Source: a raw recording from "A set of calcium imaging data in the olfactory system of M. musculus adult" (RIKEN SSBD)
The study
In vivo two-photon GCaMP imaging of the adult mouse olfactory system, from sensory neurons to mitral/tufted (M/T) cells. The collection was made to compare activity during nasal airflow (natural breathing, artificial sniffing or continuous flow) and during odors at several dilutions.

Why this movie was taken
It is one trial of a concentration series (amyl acetate, ethyl hexanoate, blank) in a living, tracheotomized mouse; here the label reads ethyl hexanoate 1:100. GCaMP3 (brighter when calcium rises) is in M/T cells, inferred to be dendrites in glomeruli. Artificial sniffing, one cycle per 0.6 s (inferred). Stimulus times are not recorded; odor onset at about 55 s is inferred from other trials, and the offset is unknown. Both panels show the same 509 x 24 µm strip, 0.66 µm per pixel. Top: fluorescence, lightly smoothed. Bottom: dF/F against the 48-53 s mean, 4 µm blur: black no change, red +30%, yellow +80%, white +150% or more, blue -25%, cyan -50%. 207 frames, 0.106 s apart, each the mean of 3 scans, cover 48.0-69.8 s of a 73 s recording. Motion and bleaching are uncorrected.

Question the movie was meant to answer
Does calcium in the strip change around odor delivery or with the sniff cycle, and if so where, when and in which direction?

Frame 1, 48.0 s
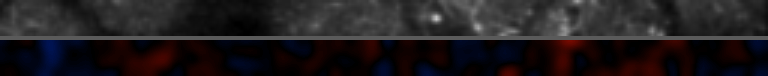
The strip probably cuts across a row of glomeruli, where the apical dendritic tufts of mitral and tufted (M/T) cells receive glutamate from sensory axons that share one odorant receptor type. GCaMP3 in the M/T cells makes the tufts visible: broad patches of textured neuropil, tens of micrometres wide, separated by darker gaps that probably hold unlabelled periglomerular cells, glia or vessels. The small bright spots in some patches could be dendrite cross-sections or strongly expressing processes; resting brightness mixes expression with calcium, so it does not rank their activity.

In other work, airflow alone drives some glomeruli, because olfactory sensory neurons are mechanosensitive as well as odor-sensitive, and periglomerular and short-axon cells shape M/T output by inhibition. Ethyl hexanoate could therefore raise calcium in some tufts and lower it in others, on top of any rhythm locked to the 0.6 s artificial sniff.

The tufts now appear to be at rest under airflow, about 7 s before the inferred odor onset. Calcium deviates only weakly, up in some patches and down in others, with no tuft strongly active. Because this frame falls inside the baseline window, these differences may be sniff-phase or spontaneous activity, noise or slight brain motion, and one frame cannot separate them.

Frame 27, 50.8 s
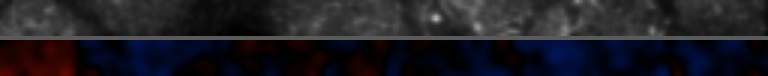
The M/T tufts already carry a weak rhythm at the inferred sniff rate before any odor arrives. Calcium in the glomerulus at one end of the strip rises about 5% above its mean every 0.6 s, near 48.4, 49.1, 49.6, 50.2 and 50.8 s, and falls about as far below it in between. Each rise fills this patch and stops near the dark gap beside it, as expected if cells sharing one receptor's input act as a unit. That makes pixel noise a poor explanation.

The next glomerulus along and the neuropil toward the other end pulse at the same rate but half a cycle apart from it, high near 48.1, 48.7, 49.3, 49.9 and 50.5 s. Airflow-driven sensory input with different delays in different glomeruli would produce this opposition, and so could interglomerular inhibition. The tissue hardly moves sideways with the rhythm, but small focus shifts cannot be excluded. None of the tufts shows a sustained change.

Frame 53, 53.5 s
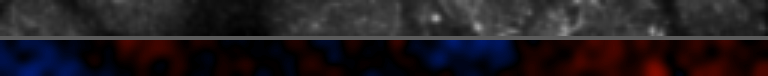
The M/T tufts are still in the pre-odor airflow state, and the glomerulus at the strip's end keeps pulsing weakly as a unit. Its calcium is high near 51.4, 52.0, 52.5 and 53.2 s and low in between, by about 5% and at most 9%. The interval stays at 0.6 s with no slower cycle of comparable strength, which strengthens the case for airflow-driven input in step with the artificial sniff.

The neighbouring glomerulus and the far neuropil keep the opposite phase, high near 51.1, 51.7, 52.3, 52.9 and 53.5 s. Delayed input or periglomerular inhibition could produce this. The tracheotomy separates lung breathing from nasal airflow, so breathing-linked motion need not follow the sniff, but small focus shifts at the sniff rate remain possible. The low patch beside the bright spot at 53.5 s is no stronger than these fluctuations, and no tuft has left baseline.

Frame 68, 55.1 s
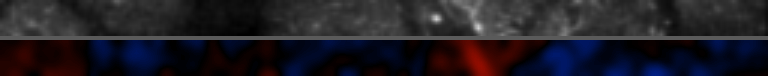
Calcium is probably beginning to rise in an M/T dendrite and the tuft around it, close to the inferred odor onset. The bright oblique process beside the isolated bright spot stays at or slightly below its mean until 55.0 s. At 55.1 s it brightens within one 0.1 s step by roughly 15-25%, and its neighbouring neuropil by less than 10%. Its shape suggests a primary dendrite, where back-propagating spikes and glutamate-driven tuft input would both raise calcium. The rise exceeds this tuft's own pre-odor rhythm of only 1-2%, but a focus shift could mimic it, and one moment cannot separate odor from an unusually strong sniff response.

The end glomerulus still fluctuates within about 7%: low through most of 53.5-54.2 s, with one sniff high nearly missing, above its mean at 54.5 s, low at 54.8 s and high again at 55.0-55.1 s. The last two highs lie one sniff apart. The far neuropil again takes the opposite phase, high near 53.5, 54.1 and 54.7-54.8 s.

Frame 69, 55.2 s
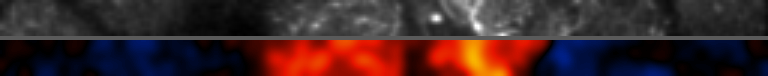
M/T tufts in two neighbouring glomeruli are now strongly activated, most likely by the first ethyl hexanoate-laden sniff. Within one 0.1 s step, the glomerulus on the near side of the isolated bright spot goes from slightly below its mean to about 20-40% above it across roughly 90 µm, and its fine dendrites stand out. Beyond the spot, the oblique dendrite climbs to about 55-70% and its surrounding tuft joins in, so the brightening at 55.1 s was probably the start of this response.

The narrow gap between them rises less than 10% and the far neuropil stays slightly below its mean, so a focus shift is now a poor explanation. Receptor-specific glutamate release, amplified by M/T spiking and dendritic coupling, would recruit whole tufts this quickly. The roughly one-frame lead could reflect higher receptor sensitivity or stronger input. The end glomerulus falls back to its mean, without a clear odor response. Whether the rise persists or follows the sniff is still open.

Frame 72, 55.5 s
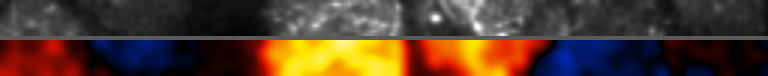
The M/T tufts of the near glomerulus have now overtaken those beyond the bright spot, although they started later. Their calcium climbs from about 30% to roughly 80% above the mean by 55.4 s, then levels off. The other tuft rises less and is highest at about 55.3-55.4 s, and its oblique dendrite is slightly weaker by 55.5 s. Starting first therefore did not mean responding most. The receptors may differ in sensitivity and maximal drive, or earlier presynaptic or periglomerular inhibition may cap the second glomerulus. GCaMP3 smooths fast activity, so a plateau could outlast a short spike burst.

The end glomerulus, near its mean until 55.3 s, rises as a unit to about 15-20% by 55.5 s. This is well above its pre-odor highs of about 5% and comes slightly earlier than its next expected sniff high, so a delayed odor response is likelier than airflow alone. The neuropil beyond the second tuft falls to about 8% below its mean and the glomerulus next to the end one to about 6% below, compatible with interglomerular inhibition but barely outside their pre-odor range.

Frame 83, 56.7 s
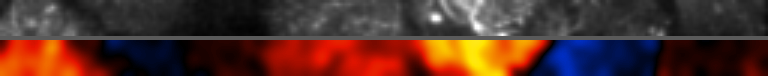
The M/T tufts now follow different time courses, although their odor responses began almost together. The near glomerulus holds about 80% until 55.6 s, steps up to nearly 100% at 55.7-55.8 s with the second sniff, then decays to about 25% by 56.7 s, with only a brief pause near 56.4 s when the third sniff should arrive. Its drive has therefore collapsed within about two sniffs. Because the other tufts are re-excited, the odor is probably still present; receptor adaptation, presynaptic GABA-B inhibition or periglomerular feedback could have curtailed it.

Beyond the bright spot, the second tuft peaks again near 55.8 and 56.5 s, roughly one inferred sniff apart, so each sniff probably re-excites it. Its early dip was therefore not a fixed ceiling.

The end glomerulus dips slightly at 55.7 s, then reaches about 57% at 56.0 s, relaxes to 25% and regains 42% at 56.6 s, a delayed, sniff-modulated odor response. Neuropil beyond the second tuft stays about 5-12% below its mean across both cycles, and deeper next to that tuft. In the blank trial this neuropil rises instead, so odor-evoked lateral inhibition is plausible, though unproven.

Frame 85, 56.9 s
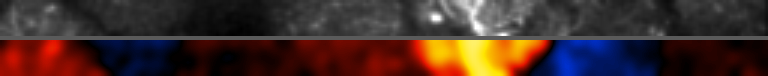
The near glomerulus has almost finished its odor response while M/T cells in the adjacent one are still being driven. Its tuft calcium drops from about 24% to 10% above the mean by 56.9 s, fading across the whole patch together. The GCaMP3 tail is therefore nearly gone and no new sniff response has replaced it, so excitatory drive here has probably been weak for about one inferred sniff. Receptor adaptation, presynaptic inhibition or periglomerular feedback remain possible causes.

Beyond the bright spot, the second tuft stays high, and its oblique dendrite climbs from about 70% to 90% after a trough at 56.8 s. This is probably the start of the next sniff-driven rise.

The end glomerulus halves from about 40% to 20%, so its high near 56.6 s was brief, about one sniff after that at 56.0 s. Sniff-modulated input fits. Neuropil beyond the second tuft remains about 10% below its mean, and up to 20% in the part nearest that tuft, which keeps lateral inhibition plausible.

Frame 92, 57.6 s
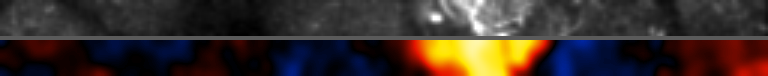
The M/T tuft beyond the bright spot is still driven once per sniff, while the other two responding glomeruli return to baseline. Its calcium peaks at about 57.0-57.1 s, dips at 57.3-57.4 s and climbs again to around 100% above the mean by 57.6 s. With the highs at 55.9 and 56.5 s, this makes a rhythm close to the inferred 0.6 s sniff, so odor probably still arrives and this tuft adapts little. Its floor stays high, perhaps because GCaMP3 decays too slowly to clear between sniffs.

The end glomerulus rebounds only to about 25% at 57.1-57.3 s, then falls nearly to its mean, so its sniff responses are shrinking. The near glomerulus slips slightly below its mean without rebounding; mild inhibition is possible, but this is within its pre-odor range.

Neuropil beyond the second tuft stays low, most strongly during that tuft's dip. Lateral inhibition would therefore need a delay; otherwise, a weak sniff input of its own may modulate it.

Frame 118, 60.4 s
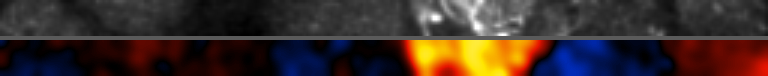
Ethyl hexanoate is probably still driving the M/T tuft beyond the bright spot about 5 s after the inferred onset, once per sniff and almost without adaptation. Its calcium peaks at about 85% near 58.2, 58.8, 59.4 and 60.1 s and falls to about 60% in between.

A separate process now emerges on the near side of the bright spot, in the gap between the near and second glomeruli. It climbs slowly from about 27% to 65% with hardly any sniff rhythm. It could be an M/T dendrite whose firing builds up over seconds; a fixed-place rise with no matching sideways shift makes drift a weaker explanation.

At the strip's far end, beyond the suppressed neuropil, another glomerulus pulses in step with the second tuft, reaching about 23-30% at 58.3, 58.9, 59.5 and 60.1 s, with troughs that rise to about 15%. Its response grows over these sniffs.

The intervening neuropil is least suppressed when both tufts peak, reaching its mean by 60.1 s. Weak sniff input on sustained inhibition fits better than immediate inhibition from each peak, though synchronous focus shifts remain possible. The near glomerulus stays about 5% low without rebounding, and the first end glomerulus shows only baseline-sized fluctuations.

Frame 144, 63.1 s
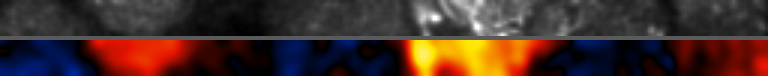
Several glomeruli change together at 61.1-61.5 s, about 6 s after the inferred odor onset, which probably marks a change in the stimulus, perhaps the end of the odor. A fourth glomerulus, just inside the first end glomerulus, rises from about 5% to 28% within 0.3 s and then peaks every sniff, at 61.3, 61.9 (32%), 62.5 and 63.1 s. Release from inhibition or an offset response fits its timing; a delayed odor response is possible, since small rises began near 59.5 s.

The first end glomerulus goes the other way, from 8% above its mean at 60.8 s to about 10% below from 61.5 s, and nearly loses its rhythm, as interglomerular inhibition would produce. The far glomerulus peaks at about 35% at 60.7 s but reaches only 11-16% after 61.8 s.

The tuft beyond the bright spot peaks on time at 60.7 and 61.2 s, then dips further and peaks late, at 62.1 and 62.7 s. Its rhythm now lags the neuropil by about a quarter cycle, so the drive or inhibition reaching it has changed timing, while its calcium is still around 70% above the mean. The process in the gap keeps climbing, to about 85%, unaffected.

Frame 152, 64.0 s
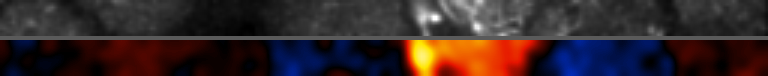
The excitation still left in the strip is now collapsing, about 9 s after the inferred odor onset, while sniff-locked input persists. In the fourth glomerulus, M/T tuft calcium falls from about 28% above the mean at 63.1 s to 11% at 63.4 s, recovers to only about 20% at 63.7 s and drops to 8% by 64.0 s. These peaks lie one inferred sniff apart, so each sniff still excites the cells, but less strongly.

The far glomerulus and the neuropil beside it follow the same phase. The tuft beyond the bright spot falls from about 60% to 40% in steps, with small rebounds at 63.3 and 63.9 s that now come almost half a cycle after the neuropil's highs. Weakening drive would let GCaMP3 fall like this, and a later arrival of residual input or phase-locked inhibition could explain the timing.

The separate process on the near side of the spot is at its highest, about 90%, just as the tuft fades, so it probably belongs to a different cell or dendrite with its own lasting drive. The first end glomerulus recovers from about 7% below its mean nearly to it, compatible with waning inhibition. Odor removal, adaptation or slow focus drift could each contribute.

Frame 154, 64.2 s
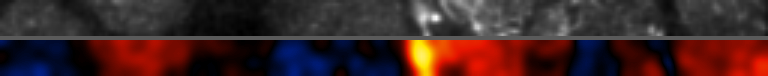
The M/T tufts of neighbouring glomeruli are on opposite halves of the sniff cycle. Those in the far glomerulus rise together from about 5% to 19% above their mean in 0.2 s, reaching about 30% in places, and the fourth glomerulus recovers from 8% to 17%. The tuft beyond the bright spot meanwhile falls from about 40% to 24%. It last peaked at 63.9 s, so this fall combines the trough of its delayed rhythm with a continuing loss of drive that leaves GCaMP3 to decay. The process on the near side of the spot hardly changes, at about 85%. These opposite directions make a uniform focus shift a poor explanation.

The neuropil beyond the second tuft returns from about 10% below its mean to slightly above it, except in a narrow core, as weak sniff input on fading inhibition would produce. The first end glomerulus slips to about 5% below its mean, again opposite to the far one as before odor, so a sniff rhythm now rides on its recovery.

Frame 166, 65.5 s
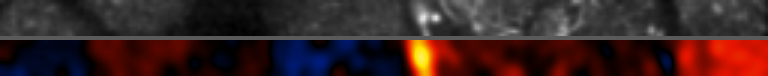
The M/T tuft beyond the bright spot is still rhythmic while it fades, and is out of step with its neighbours. Its calcium peaks at about 30% above the mean at 64.5 s, drops to 13%, regains 23% by 65.1 s and falls to about 10% by 65.5 s. The far glomerulus does the reverse, high at 64.3, 64.8 and 65.5 s. The tuft now peaks half a cycle after the far glomerulus and the neuropil, completing a delay that began near 61.5 s.

Before odor this tuft's rhythm was only 1-2% and nearly in step with the neuropil, so this is not simply its airflow rhythm coming back. Residual odor arriving at another sniff phase, or phase-locked inhibition, could explain it. Its falls are no faster than the decay of the odor-driven tufts, so calcium clearance alone can account for them, though local focus movement remains possible.

The fourth glomerulus fades to near baseline with small rebounds, and the near one stays steadily about 5% low. The process on the near side of the spot eases from about 83% to 75% with little rhythm, long after neighbouring tufts have lost most of their calcium, suggesting persistent firing in one cell.

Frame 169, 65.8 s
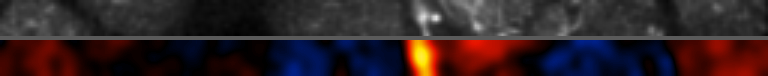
The odor-excited circuit is settling to weak sniff rhythms, with neighbouring glomeruli taking opposite phases. As the far glomerulus's M/T tuft falls from about 26% to 12% above its mean, the tuft beyond the bright spot rises from about 10% to 14%, and up to about 25% in its brightest part. Its highs at 64.5, 65.1 and 65.8 s are each one inferred sniff apart, so the delayed phase has repeated.

The first end glomerulus joins this phase, rising from about 2% below to 9% above its mean, as large as its pre-odor sniff highs. The fourth fades to baseline. The neuropil beyond the second tuft drops from about 5% above its mean to 5% below, so its present low looks more like a sniff trough than sustained suppression.

Different input delays or phase-locked inhibition could create this alternation. The far tuft's fall is about as fast as the decay of the odor-driven tufts earlier, so it fits GCaMP3 clearance, though rhythmic focus movement acting differently on each structure remains possible. The process on the near side of the spot and the slightly low near glomerulus barely change.

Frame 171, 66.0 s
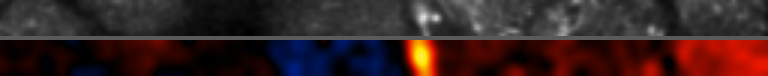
The M/T tufts have swung to the opposite half of the inferred sniff cycle, so the alternation between glomeruli continues. Calcium in the far glomerulus climbs from about 12% to 23% above its mean. The tuft beyond the bright spot falls from 14% to 7%, and the first end glomerulus from 9% nearly to its mean. The far tuft's highs at 64.3, 64.8, 65.5 and now 66.0-66.1 s keep close to the 0.6 s rhythm, which fits airflow input arriving at different phases or phase-locked inhibition.

The neuropil beyond the second tuft recovers from about 5% below its mean to 8% above it, so its low at 65.8 s was a trough; sustained suppression has probably faded here. The fourth glomerulus regains only about 5%.

These swings are only slightly larger than those before odor, so rhythmic focus movement could still contribute. The near glomerulus, about 5% low, and the process on the near side of the spot barely change, making a uniform shift unlikely.

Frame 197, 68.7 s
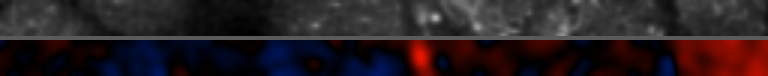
The last strongly active M/T process is winding down, while a few dendrites in the near glomerulus wake up. The process on the near side of the bright spot eases from about 70% above its mean at 66.0 s to 60% at 67.3 s, then fades faster, to about 22% by 68.7 s, without clear sniff-by-sniff rebounds. It dims while the neighbouring bright spot remains clear, so bleaching or a broad focus loss is unlikely. This is much slower than GCaMP3 clearance in the odor-driven tufts, so gradually ending spikes in a late-firing cell fit better.

The near glomerulus stays 5-7% low until 67.9 s. From about 68.2 s several small dendrite-like spots in it brighten above baseline, first near 68.4 s, while the tissue between them changes little. Recovery from adaptation or inhibition in single M/T dendrites could do this; a slight focus drift is the alternative.

The alternation continues every 0.6 s. The far glomerulus is high, at about 22-27%, near 66.6, 67.3, 67.9 and 68.5 s and falls to 11-13% between; the neuropil beside it follows. The second tuft and first end glomerulus peak in the gaps. This supports input with different delays or phase-locked inhibition; rhythmic focus movement is not excluded.

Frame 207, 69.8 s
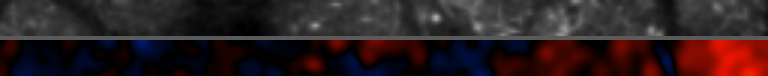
The M/T tufts now run mainly on a sniff-like rhythm, and dendrites of the near glomerulus join it as the late-firing process reaches baseline. That process fades from about 22% to 4% above its mean without clear rebounds, as expected if its spiking has ended and GCaMP3 is clearing.

In the near glomerulus the small dendrite-like spots pulse up to 40-75% above their own baseline at 69.1 and 69.7 s, one sniff apart and in step with the far glomerulus. The patch as a whole only returns to its mean, so a few M/T dendrites, rather than the whole tuft, probably regain drive after their long suppression; focus drift toward these dendrites is the alternative.

The far glomerulus is high at 69.1 s (about 26%), eases to 12% at 69.4 s and is high again from 69.6 s. The neuropil beside it pulses in step, up to 17%, and the fourth glomerulus weakly so. The first end glomerulus and second tuft dip by a few percent at these highs. Opposed input timing or phase-locked inhibition fits, but the neuropil's fall within 0.2 s is faster than the odor-driven tufts decayed, so focus movement may contribute.

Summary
In a glomerulus, sensory axons sharing one receptor excite M/T tufts, while local interneurons shape the output. Before odor (48.0-55.0 s), several tufts pulsed by about 5% every 0.6 s, the inferred sniff rate, with the first end glomerulus half a cycle from the fourth glomerulus and the far neuropil. At 55.1-55.2 s, tufts on both sides of the bright spot activated. The near one reached almost 100% above baseline with the second sniff, then decayed by about 57 s and stayed about 5% low. The tuft beyond the spot peaked near 85% with every sniff until 61.2 s, then at a delayed phase as it faded by about 66 s. The first end glomerulus responded briefly (55.5-57.5 s), and the far one rose to about 30% by 58.9-60.1 s. Neuropil beyond the second tuft was suppressed for much of 55-63 s, probably by lateral inhibition. At 61.1-61.5 s several glomeruli changed together: the fourth switched on (about 30%), the first end one fell about 10% below its mean and the far one weakened. A separate process on the near side of the spot rose slowly from about 58 s, peaked near 90% at 63.4 s and faded by 69.8 s. At the end the far glomerulus still pulsed between about 12% and 26%, and a few dendrites in the near glomerulus began pulsing with it.

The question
Yes for odor delivery, and largely yes for the rhythm. Calcium rises sharply in two tufts at 55.2 s while the gap between them changes little, which argues against a focus shift. The blank trial of the same strip shows neither these rises nor the slow process. It does show rises of about 10% in the far glomerulus and the neuropil from about 55.5 to 61 s, so part of the far glomerulus's early response may come from flow or valve switching, while the neuropil's fall in this trial is opposite to the blank. The 0.6 s rhythm is present throughout, with negligible sideways motion, and the second tuft peaks once per sniff from 55.8 to 61.2 s. The changes at 61.1-61.5 s, together with the collapse of the leading responses from about 61 s in three other odor trials, suggest that odor ended then, about 6 s after onset. The sniff and the valve were not recorded, however, and focus movement at the sniff rate remains possible.

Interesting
First, neighbouring glomeruli gave transient, sustained, delayed and apparently offset-timed responses to what was probably one odor delivery. The fourth glomerulus's rise near 61 s recurs at ethyl hexanoate 1:300. Receptor adaptation, presynaptic inhibition or release from interglomerular inhibition could set these time courses. I am fairly confident of the difference, not its cause. Recording the valve, imaging sensory terminals together with M/T tufts, then blocking GABA-B receptors would separate input from circuit effects.

Second, the second tuft's rhythm slipped by about a quarter cycle at 61.5-62 s and by half a cycle by 65 s, relative to the neuropil. Its weak pre-odor rhythm was nearly in step with that neuropil, so this is not simply airflow re-emerging; residual odor at another sniff phase, or timed inhibition, might cause it. Confidence in the shift is moderate to high, in the cause low. Recording the sniff, varying its rate and adding a calcium-insensitive reference fluorophore would test this.

Third, the process in the gap built up over about 6 s, hardly followed the sniff and outlasted its neighbours by several seconds. It recurs in the same place in three other odor trials, but with other timings, and not in the blank, so drift is a poor explanation. It could belong to one persistently firing M/T cell. Confidence is fairly high that it is odor-evoked, lower about the cell; tracing it to its soma and recording spikes would decide.

